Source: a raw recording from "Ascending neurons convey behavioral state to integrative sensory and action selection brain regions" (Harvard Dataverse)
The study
The authors screen Drosophila driver lines that label a few ascending neurons, which run from the ventral nerve cord to the brain. They image the axons in the neck connective by two-photon microscopy while a tethered adult female behaves on a ball, spontaneously or after CO2 puffs.

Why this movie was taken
It is an excerpt of the representative video for one of 50 lines; different lines label different neurons and are not each other's controls. SS41815 split-Gal4 drives OpGCaMP6f (cyan, calcium) and tdTomato (red, activity-independent); overlap looks whitish. Top: side camera, fly facing right, scale unknown. Bottom: synchronized axon cross-section, about 0.13 µm/pixel horizontally. White outlines and magenta numbers (0, 1) are drawn axon ROI marks and can hide part of an axon. 300 frames at 30 frames/s, 0 to 9.97 s; the two-photon image updates only about 4.3 times/s. A CO2 puff ended about 1.2 s before the start; none is recorded within. The panel is a noisy, compressed rendering, not dF/F, so small calcium changes may be invisible. Black margins are probably padding or motion correction. The fastest leg steps are barely resolved.

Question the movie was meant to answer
Does the calcium signal in these axons change with what the fly is doing, and if so, with which behaviour?

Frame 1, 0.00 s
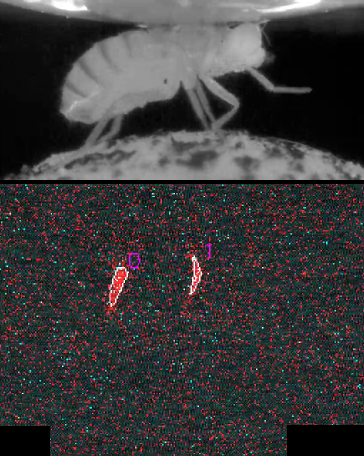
Ascending neurons carry reports from the ventral nerve cord, where leg and body motor circuits lie, up to the brain through the neck connective. The two axon profiles in the cross-section are probably a left-right pair, one on each side of the connective, though the frame alone cannot prove it. When such a neuron fires, calcium enters through voltage-gated channels, and OpGCaMP6f brightens within a fraction of a second and decays more slowly. tdTomato ignores calcium, so it marks where the axon is and exposes movement of the tissue. The experiment asks whether OpGCaMP6f rises against that reference when the tethered fly walks, grooms, rests or moves another body part, which would show what message these cells send.

At present both axons look close to baseline: tdTomato dominates inside both outlines, with no clear OpGCaMP6f signal above the noise, although a small rise could be hidden. The fly holds a foreleg stretched forward, clear of the ball, while middle and hind legs reach down to it. This could be the swing phase of a step or a held pose; one frame cannot separate them. The CO2 puff ended only 1.2 s ago, so the fly may still be reacting to it.

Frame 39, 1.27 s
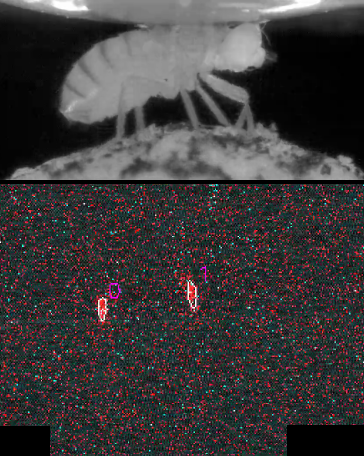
The ball-walking circuit is now engaged: the fly first plants its raised foreleg while the ball's surface pattern stays almost still. From about 0.3 s the legs take up new positions in turn and the pattern slides backward beneath them, so this is forward stepping that turns the ball. This makes the opening pose more likely part of a movement than a lasting hold. The abdomen curls toward the ball from about 0.2 to 1.1 s while the fly steps. By 1.27 s it has lifted again, and both forelegs are down and drawn back beneath the head, perhaps a stance phase or a brief pause.

Across this bout neither axon shows a clear OpGCaMP6f rise; tdTomato still dominates both. Both profiles drop together as the abdomen first curls, become shorter, and vary in spacing, probably because the connective is displaced and deformed as the body moves, which changes where the optical section cuts each axon. Smaller profiles therefore do not mean lower activity. If these neurons strongly reported walking, sustained stepping should have brightened them, so this bout gives no support for that, though a weak response could be hidden.

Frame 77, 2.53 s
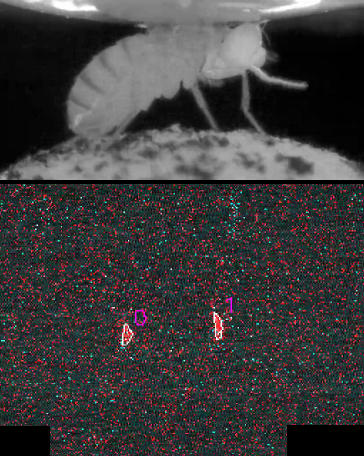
The fly's motor circuits switch from stepping to a braced posture, then back to leg movement. From about 1.33 to 1.50 s the fly stands with its abdomen lifted and forelegs drawn in, while the ball rolls briefly forward, opposite to its walking direction. This could be a short backward push. The abdomen then curls down again until, by 1.70 s, its tip nearly reaches the ball, and the hind legs lie low along its underside. The fly holds this pose with the ball almost still until about 2.10 s. By 2.33 s the legs take new positions, the ball's surface pattern slides backward and one foreleg stretches forward. At 2.53 s that foreleg is raised clear of the ball, while the abdomen stays bent. This could be a long reaching step or a push against the ball; its purpose is not visible here.

Neither axon shows a clear OpGCaMP6f rise during the abdominal bend, the pause or the renewed movement; tdTomato still dominates both. Abdomen bending thus joins walking as a behaviour without a strong visible response, though weak signals could be hidden. Both profiles sit highest while the abdomen is lifted, at 1.30 s, and drop as it curls, which again fits connective movement rather than activity.

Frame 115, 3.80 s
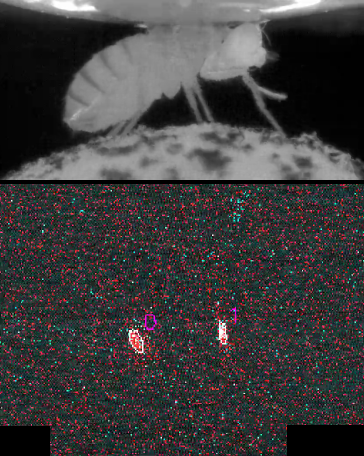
The leg motor circuits are now in sustained walking. The raised foreleg comes down by 2.73 s, and forelegs are stretched forward, lifted or replanted again through 3.80 s, while the middle legs change stance. The ball's surface pattern mostly slides backward, with a short forward roll at about 3.0 to 3.17 s, so forward walking is briefly interrupted. This makes the 2.53 s reach more likely a long swing phase than a separate push. The abdomen stays bent during stepping, its tip slightly higher by the end, so that posture does not require the legs to stop.

OpGCaMP6f shows no clear rise in either axon through most of this stepping, long enough for repeated activity to build up a calcium signal. This strengthens the case against a strong walking response. Axon 1 does look whitish in the two-photon update at 3.63 s, with a few OpGCaMP6f specks around both axons. A small rise is possible, but one update partly covered by outline marks cannot establish it. The axon profiles lengthen and tilt together at 2.97 s, then become compact and closer by 3.17 s. Such shared changes in tdTomato fit the connective being pulled and shifted during walking, not altered firing.

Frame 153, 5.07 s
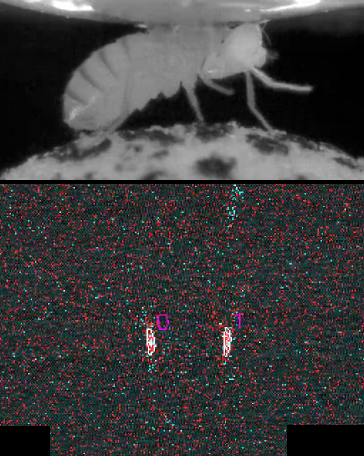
The leg motor circuits keep the fly walking, then pause it near the end. One foreleg is planted by 4.00 s, and a foreleg swings out straight ahead at 4.43 s, lowers through 4.63 s and is down by 4.87 s. The ball mostly turns backward under the fly, but rolls forward between about 4.17 and 4.37 s, so forward drive lapses briefly. It then stands still from 4.87 to 5.0 s before sliding backward again as a foreleg and a middle leg lift, the start of another step. The abdomen stays bent throughout.

Up to 4.87 s neither axon shows a strong OpGCaMP6f rise, again arguing against a strong walking response. In the 4.33 s update a compact body bright for both OpGCaMP6f and tdTomato appears between the two axons and is gone one update later. Something that enters and leaves this fast is probably tissue carried through the section, either autofluorescent or another labelled process, as the fly's movement shifts the connective. At 5.04 s OpGCaMP6f specks appear in axon 0 and around both profiles. This may be calcium beginning to rise in both cells, but one update this close to the noise cannot establish it. tdTomato profiles narrow and change tilt and spacing, as expected from connective movement.

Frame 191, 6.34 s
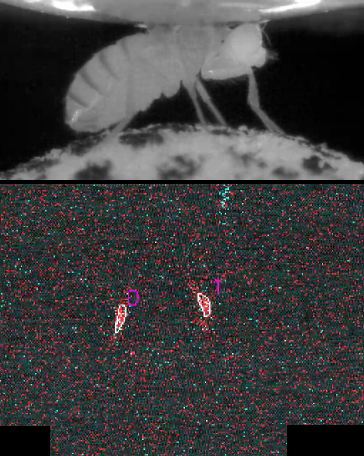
The leg motor circuits end the walking bout, then move the forelegs on their own. The ball keeps turning backward under the fly until about 5.33 s, pauses, and slides once more from 5.43 to 5.63 s while the legs are still being replanted. After a slight forward rock near 5.8 s it stays almost still. At 6.03 s one foreleg lifts, and by 6.14 s both are stretched ahead while the middle legs hold their stance; by 6.34 s the forelegs are down. This could be a reach or an aborted grooming movement, since no rubbing is seen.

As walking ends, axon 0 shows the clearest OpGCaMP6f rise so far: it turns whitish for three updates, from 5.27 to 5.93 s, while axon 1 stays narrow and changes little. At 5.50 s OpGCaMP6f fills the outlined profile and spreads past it, over five times its average surplus at that edge during earlier walking. tdTomato widens too, but axon 0 was about as large at 0.00 s without this signal, so a bigger profile alone does not explain it. A one-sided calcium rise is therefore likely. At 5.50 s, however, the profile has a tdTomato-rich flank beside the whitish part, so a second structure moving into the section remains possible. By 5.97 s the rise is gone, and tdTomato dominates both axons during the foreleg lift, which evokes no clear response.

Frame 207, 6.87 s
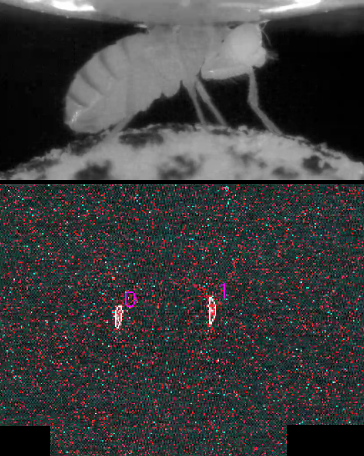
The leg motor circuits now hold a quiet standing posture: the forelegs stay planted, the middle legs keep their stance, the abdomen remains curled and the ball's pattern stays essentially still. Standing like this still needs steady muscle tone to support the legs, so it is rest from stepping rather than motor silence.

This pause provides a within-fly comparison for walking. Axon 1 looks whitish inside its outline in one two-photon update, from 6.44 to 6.64 s, and axon 0 has a few OpGCaMP6f specks around it; tdTomato dominates again by 6.70 s. A brief calcium rise after the foreleg movement is possible, but a single update partly covered by the outline cannot establish it. Otherwise both axons resemble their appearance during most of the walking. Axon 0's stronger whitening as walking ended has not returned.

The axons still move closer together, then farther apart and become slimmer, although the legs are still. The connective's displacement therefore does not require stepping. Unseen neck-muscle or other internal movements may contribute; gut movement is less likely if the foregut over the nerve cord was cut away, as in a published dissection for this kind of imaging (PMC6197219).

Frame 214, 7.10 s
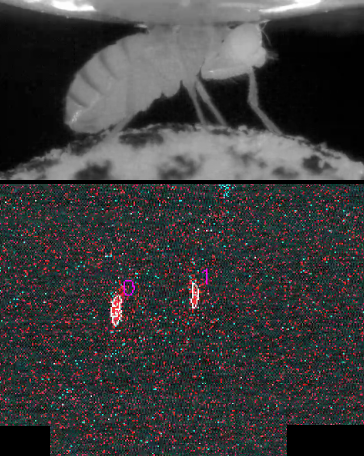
The fly's motor circuits keep holding the same standing posture: the legs stay planted, the abdomen remains curled and the ball does not turn. Steady muscle tone is probably all that is needed here, with no visible new movement command.

The connective nevertheless shifts again inside this still animal. In the single two-photon update at 6.90 s, both axons are displaced the same way, axon 1 much farther than axon 0, so their spacing shrinks by about a sixth. Axon 0 shows a larger tdTomato profile while axon 1 stays slim. Since tdTomato does not follow calcium, the larger profile points to axon 0 being cut at a different level or angle, not to stronger firing. This supports internal movement, perhaps of neck muscles, as one cause of the displacement.

tdTomato still dominates inside both outlines, and scattered OpGCaMP6f specks beside them do not exceed the noise. Quiet standing therefore evokes no clear response, and the possible brief brightening of axon 1 near 6.5 s has not returned.

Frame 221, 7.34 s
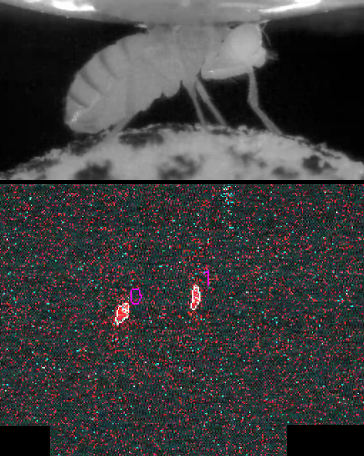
The fly's motor circuits keep the standing posture unchanged: legs, curled abdomen and ball all stay still. With stepping over for more than a second, any strong walking-related calcium should by now have largely decayed, because GCaMP6f signals usually fall within a few hundred milliseconds. Both axons look much as they did during most of the walking, with tdTomato dominating. This again argues against a strong signal sustained through walking, although a weak one could be hidden. Only axon 0's whitening as walking ended, at 5.27 to 5.93 s, stands out from this resting appearance.

The connective deforms once more in the single two-photon update at 7.14 s. Axon 0 shifts toward axon 1 and its tdTomato profile becomes about a third shorter and tilted, while axon 1 moves less and looks slightly broader. The unequal movement suggests local bending or stretching of the connective rather than a simple shift, probably from internal movement, though distortion during the scan could contribute. It gives no evidence of changed firing.

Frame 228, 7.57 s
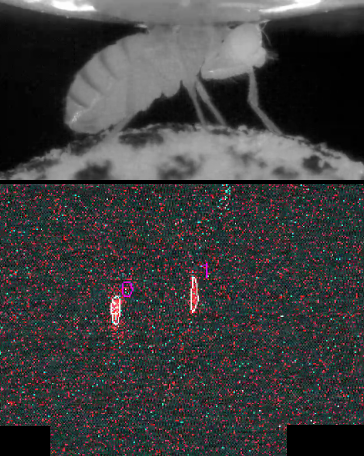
The fly's motor circuits keep the standing posture, with legs, curled abdomen and ball all still, while the connective largely springs back from its last deformation. In the single two-photon update at about 7.37 s, axon 0 moves away from axon 1 and loses its tilt, and both tdTomato profiles lengthen, axon 1 by nearly half. This reversal within one update fits soft tissue that is pushed and then released, perhaps by neck muscles or fluid movement that the side camera cannot show. The sampling is too slow to tell whether the movement is rhythmic, and motion during the scan could add to the stretching.

A longer profile here does not mean more calcium, because the activity-independent tdTomato shows the same change. Axon 0 looks paler inside, but outline marks cross much of it, and axon 1 remains dominated by tdTomato. Neither cell gives convincing evidence of an OpGCaMP6f response during continued standing.

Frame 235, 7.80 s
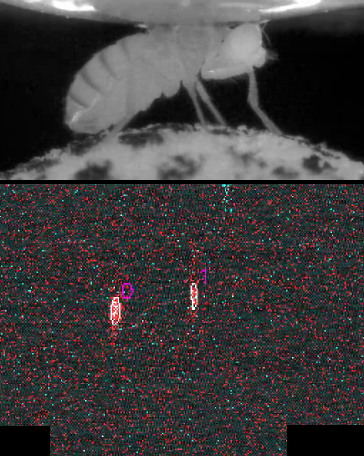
The fly's motor circuits keep the standing posture: legs, curled abdomen and ball remain still, now for over a second since the forelegs came down. Neither ascending axon adds a response. Axon 1 is still dominated by tdTomato, and axon 0 is still pale where outline marks cross it, so OpGCaMP6f shows no convincing change during continued rest.

The only change comes in the single two-photon update at 7.60 s. The outline of axon 1 shortens by about a quarter, while axon 0 keeps its length and the spacing between the axons hardly changes. Faint tdTomato continues above and below both outlines, most clearly around axon 1, so the labelled profile extends past its drawn edge. The lengthening I reported at 7.57 s may therefore partly reflect where the outline was drawn, not only stretching of the axons. A slight tissue movement that dims or blurs axon 1's ends is probably also involved; reduced firing would not explain a change in activity-independent tdTomato.

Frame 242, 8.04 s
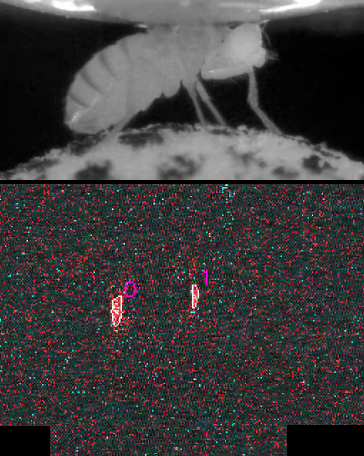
The fly's motor circuits keep the standing posture, with legs, curled abdomen and ball still, and the connective now moves much less than it did at 6.9 to 7.4 s. In the single two-photon update at about 7.84 s, the two axons keep nearly the same position and spacing. Axon 0's tdTomato profile becomes slightly longer and more slanted, while axon 1's outline shortens a little. Such small differences could come from slight tissue tilt or from redrawing the outlines around noisy edges, so they need no change in firing. Whatever pushed the connective earlier has probably eased for now.

A few OpGCaMP6f specks lie inside and just below axon 1, but similar specks are scattered through the surrounding field, so they do not establish a calcium rise. Axon 0 shows tdTomato between the marks crossing it, which supports reading its earlier paleness as mostly outline. Continued rest still evokes no clear response in either axon.

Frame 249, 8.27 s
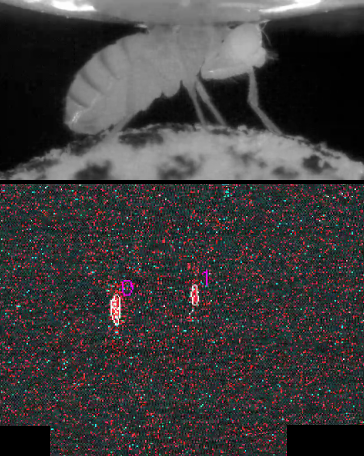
The fly's motor circuits keep the standing posture, now for almost two seconds since the forelegs came down: legs, curled abdomen and ball all stay still. A pause this long gives OpGCaMP6f ample time to return to baseline, so the axons' present appearance is a fair resting reference. They look much as they did during most of the walking, with tdTomato still dominating inside both outlines, which again argues against a strong signal sustained through walking but leaves room for a weak or tonic one. Axon 0's whitening as walking ended remains the exception.

The connective also remains nearly quiet. In the single two-photon update at about 8.07 s, axon 0 loses the slight slant it had at 8.04 s, axon 1's outline shortens a little, and their spacing hardly changes. That quick reversal fits small tissue tilt or outline redrawing rather than renewed deformation. A few OpGCaMP6f specks just below axon 0 are no brighter than those scattered elsewhere, so neither cell shows a convincing response.

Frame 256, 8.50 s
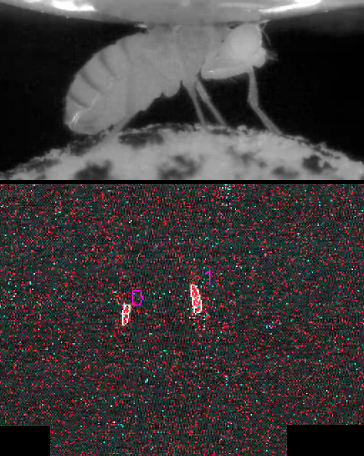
The fly's motor circuits keep the standing posture, with legs, curled abdomen and ball all still, but the connective deforms again, so the easing I noted at 8.04 s was only temporary. In the single two-photon update at 8.30 s, axon 0 shifts toward axon 1, narrowing their spacing by about a tenth. Axon 0's tdTomato profile becomes about a third shorter while axon 1's lengthens by about half, and their upper ends lean toward each other.

This resembles the deformation at 7.14 s, so the same internal movement, perhaps of neck muscles, may be recurring. Two similar events do not establish a rhythm, and motion during the scan could contribute.

The opposite length changes fit local bending that alters how each axon is cut. A few OpGCaMP6f specks lie just below axon 1, mixed with tdTomato, but tdTomato dominates inside both outlines, so neither cell shows a convincing calcium rise.

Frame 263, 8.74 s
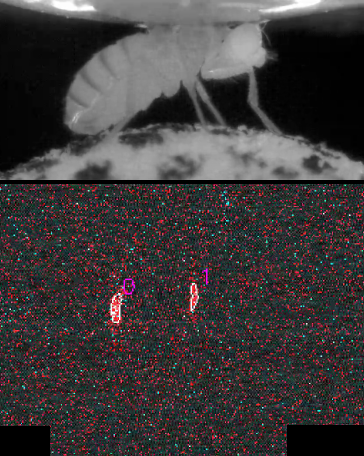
The fly's motor circuits keep the standing posture, with legs, curled abdomen and ball all still, while the connective springs back from the deformation at 8.30 s. In the single two-photon update at about 8.54 s, axon 0 moves away from axon 1 and their spacing widens by about a tenth. Axon 0's tdTomato profile regains the length it had lost, while axon 1 becomes slimmer and more upright.

The same sequence, deformation followed by recovery one update later, occurred at 7.14 and 7.37 s. This strengthens the idea of a recurring internal push and release, perhaps from neck muscles, but two cycles sampled this slowly do not establish a rhythm.

Axon 0 looks paler inside, probably because outline marks cross it, and faint tdTomato continues below its drawn edge. The OpGCaMP6f specks near axon 1 at 8.50 s have not persisted, so they were probably noise. Neither axon shows a convincing calcium rise during rest.

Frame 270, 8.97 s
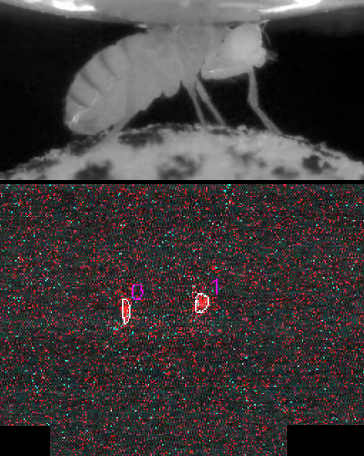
The connective is displaced again in this standing fly, in a different way from the push and release I described at 8.74 s. In the single two-photon update at about 8.77 s, both axons move the same way by roughly 1 µm across the connective and keep nearly the same spacing. Axon 1's tdTomato profile becomes about a quarter shorter and nearly twice as wide, while axon 0's becomes slimmer.

A shared shift with unequal reshaping suggests that the tissue moved as a whole and also tilted or twisted, so each axon is cut differently. Neck muscles could cause this, but the varied pattern weakens my idea of one recurring cycle.

Legs, curled abdomen and ball stay still. tdTomato fills axon 1, so its rounder profile does not indicate firing. A few OpGCaMP6f specks at axon 0's lower end resemble those elsewhere; neither cell shows a convincing calcium rise.

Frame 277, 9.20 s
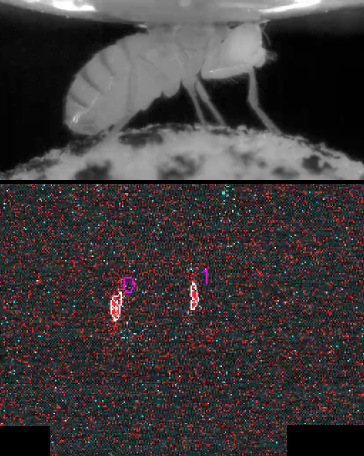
The connective springs back from its last displacement while the fly's motor circuits keep the standing posture, now for almost three seconds. In the single two-photon update at 9.00 s, both axons move the same way by roughly 1 µm across the connective and keep nearly the same spacing. Axon 1's tdTomato profile becomes about a third longer and little more than half as wide, undoing the rounding at 8.77 s, while axon 0's lengthens and slants slightly.

Recovery one update later also followed the deformations at 7.14 and 8.30 s. This restores some support for repeated internal push and release, perhaps by neck muscles, although the form differs each time and the sampling cannot show a rhythm.

Legs, curled abdomen and ball stay still. A few OpGCaMP6f specks lie below axon 0 and above axon 1, but outside the outlines and no stronger than specks far from either axon. Axon 0's paleness is mostly outline marks, so neither cell shows a convincing calcium rise.

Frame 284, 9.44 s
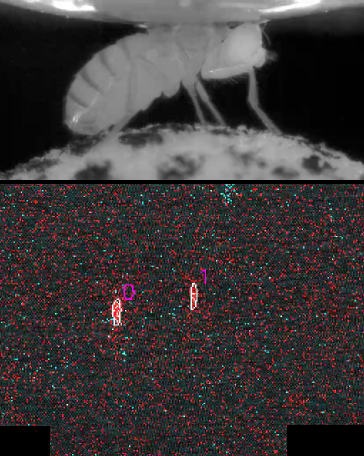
The fly's motor circuits keep the standing posture, now for about three seconds, with legs, curled abdomen and ball all still, while the connective deforms mainly around axon 0. In the single two-photon update at about 9.24 s, axon 0 shifts along its own long axis by about a fifth of its length and its tdTomato profile loses its slanted tip, while axon 1 stays in place and becomes only slightly slimmer. One axon moving alone points to local bending or twisting rather than a shift of the whole tissue, and motion during the scan could contribute.

A compact patch of OpGCaMP6f-channel signal strengthens at the field edge, well away from both axons. A patch has come and gone near there since 0.13 s, and it was absent at 0.00 and 1.30 s, when both axons also sat farthest toward that edge. It lacks matching tdTomato, so it is probably autofluorescent tissue, perhaps trachea or cuticle, moving with the connective rather than an active labelled axon. A few specks touch axon 0's lower end, but tdTomato dominates both profiles, so neither cell shows a convincing calcium rise.

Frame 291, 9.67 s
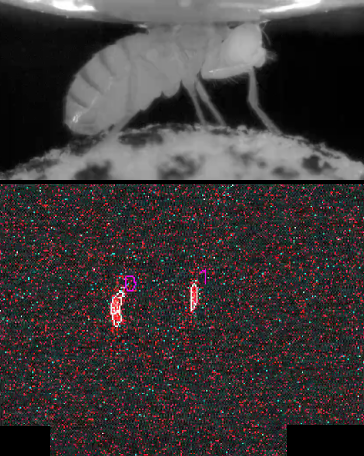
The connective recovers from the deformation around axon 0 while the fly's motor circuits keep the standing posture, with legs, curled abdomen and ball all still. In the single two-photon update at about 9.47 s, axon 0's tdTomato profile becomes about a third longer and clearly broader, and its slanted tip returns. Axon 1 stays in place and hardly changes. This is the fourth deformation during the pause to reverse one update later, which fits soft tissue briefly pushed and released, perhaps by neck muscles, although the sampling still cannot show a rhythm.

The OpGCaMP6f-channel patch at the field edge almost vanishes in the same update. That timing supports tissue moving out of the section, though a brief signal from another source remains possible. The specks at axon 0's lower end also vanish, so they were probably noise. tdTomato dominates both axons, and axon 0's larger profile appears in this activity-independent marker, so neither cell shows a convincing calcium rise at rest.

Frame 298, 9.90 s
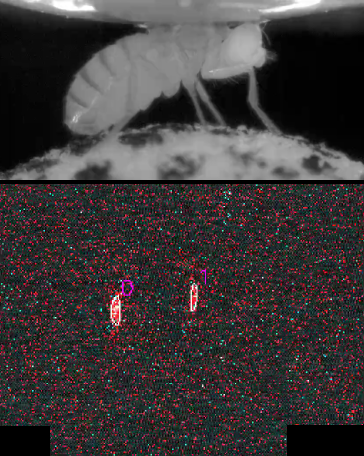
The connective deforms around axon 0 once more while the fly's motor circuits keep the standing posture, with legs, curled abdomen and ball all still. In the single two-photon update at 9.70 s, axon 0's tdTomato profile loses its slanted tip and becomes about a sixth shorter, while axon 1 hardly changes. The OpGCaMP6f-channel patch at the field edge stays faint, hardly stronger than at 9.47 s, whereas it was clear when axon 0 lost its tip at 9.24 s. The patch therefore does not reliably follow axon 0's shape, and one local tissue movement behind both is only a guess.

Axon 0 has a few pale pixels at its centre, no longer explained by outline marks crossing it. A slight calcium rise is possible, but bright tdTomato with noise could look the same, and no movement accompanies it.

Across the excerpt so far, early walking, abdominal bending, foreleg lifting and rest evoke no convincing response. The one likely rise is axon 0's whitening at 5.27 to 5.93 s, as walking ended, and it happened once and on one side. These cells may report the halt or something not shown here, or respond too weakly to see in this rendering.

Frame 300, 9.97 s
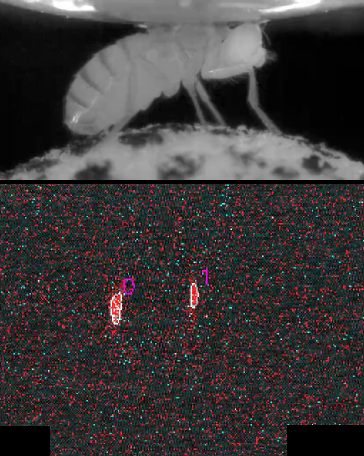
The connective partly springs back around axon 0 while the fly's motor circuits keep the standing posture to the end, with legs, curled abdomen and ball all still. In the single two-photon update at about 9.94 s, axon 0's tdTomato profile regains its slanted tip and lengthens slightly. Axon 1 becomes about a tenth shorter and a little broader, with faint tdTomato continuing below its drawn edge. This again fits soft tissue pushed and released, perhaps by neck muscles.

The pale pixels at axon 0's centre are gone after one update and tdTomato fills the profile, so they were more likely noise over bright tdTomato than a calcium rise. The OpGCaMP6f-channel patch at the field edge becomes a few scattered specks, too faint to test its link with axon 0's shape.

The excerpt therefore ends with no sign that standing drives these cells. Its one likely calcium rise remains axon 0's, as walking ended at 5.27 to 5.93 s, and a single event cannot tie it to that behaviour. Weak or tonic activity, or a response to some other behaviour, remains possible.

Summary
Ascending neurons carry signals from the motor circuits of the ventral nerve cord to the brain. Firing lets calcium in and brightens OpGCaMP6f, while tdTomato marks the axons regardless of activity. The fly begins with a foreleg raised, then steps forward from about 0.3 s with its abdomen curled. The abdomen lifts at about 1.2 to 1.5 s as the ball rolls briefly forward, then curls again by 1.70 s, and the fly pauses until about 2.10 s. Stepping resumes, with short reversals of the ball, and halts in stages from about 4.9 to 5.6 s. Both forelegs stretch out at 6.14 s and are down by 6.34 s. The fly then stands with its abdomen curled until 9.97 s. tdTomato dominates both axons almost throughout. The exception is axon 0, where OpGCaMP6f rises for three updates at 5.27 to 5.93 s. Briefer whitening of axon 1, at 3.63 s and near 6.5 s, remains ambiguous. The axons shift and change shape during walking and standing alike. As tdTomato changes too, the connective is probably moving and each axon is cut differently.

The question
The movie answers this partly. Walking at 2.73 to 4.87 s lasted long enough to build up calcium, yet both axons look much as they do at rest, which argues against a strong response sustained through walking. The one likely calcium rise is axon 0's, as walking ended. It is much stronger than at rest, axon 1 does not share it, and it is gone before the forelegs lift. Axon 0's profile also widens then, but it was about as large at 0.00 s without this signal, so size alone does not explain it; another structure entering the section still could. A single event cannot show whether halting drives it. Abdominal bending and foreleg stretching are too rare to judge firmly. Weak or tonic activity, and responses to puffs or grooming, remain untested. Extracted OpGCaMP6f/tdTomato ratios over many walking stops are needed.

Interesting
First, the connective deforms while the legs are still, often reversing one update later (7.14 to 7.37 s, 8.77 to 9.00 s). I am fairly confident of movement, but its cause is a guess. Neck muscles could push it; gut is less likely if the foregut was cut away, as in a published dissection for this kind of imaging (PMC6197219). Faster volumetric imaging with the neck filmed could test this.

Second, OpGCaMP6f-channel signal recurs at the field edge without matching tdTomato from 0.13 s on, strongest around 5.7 to 6.4 s. It is weak or absent at 0.00 and 1.30 s, when the abdomen is lifted and both axons sit nearest that edge, so it probably moves with the tissue. Similar patches appear in a recording of another line (SS52147), which makes autofluorescent tissue likely, though unproven; imaging flies without OpGCaMP6f would test it.

Third, the abdomen stays curled from about 1.7 s, through walking and rest. The posture is clear; its meaning is not. It could be a lingering CO2 reaction, an egg-laying-like posture or a tether effect. Comparing puffed with air-only trials, and mated with virgin females, would help separate these.

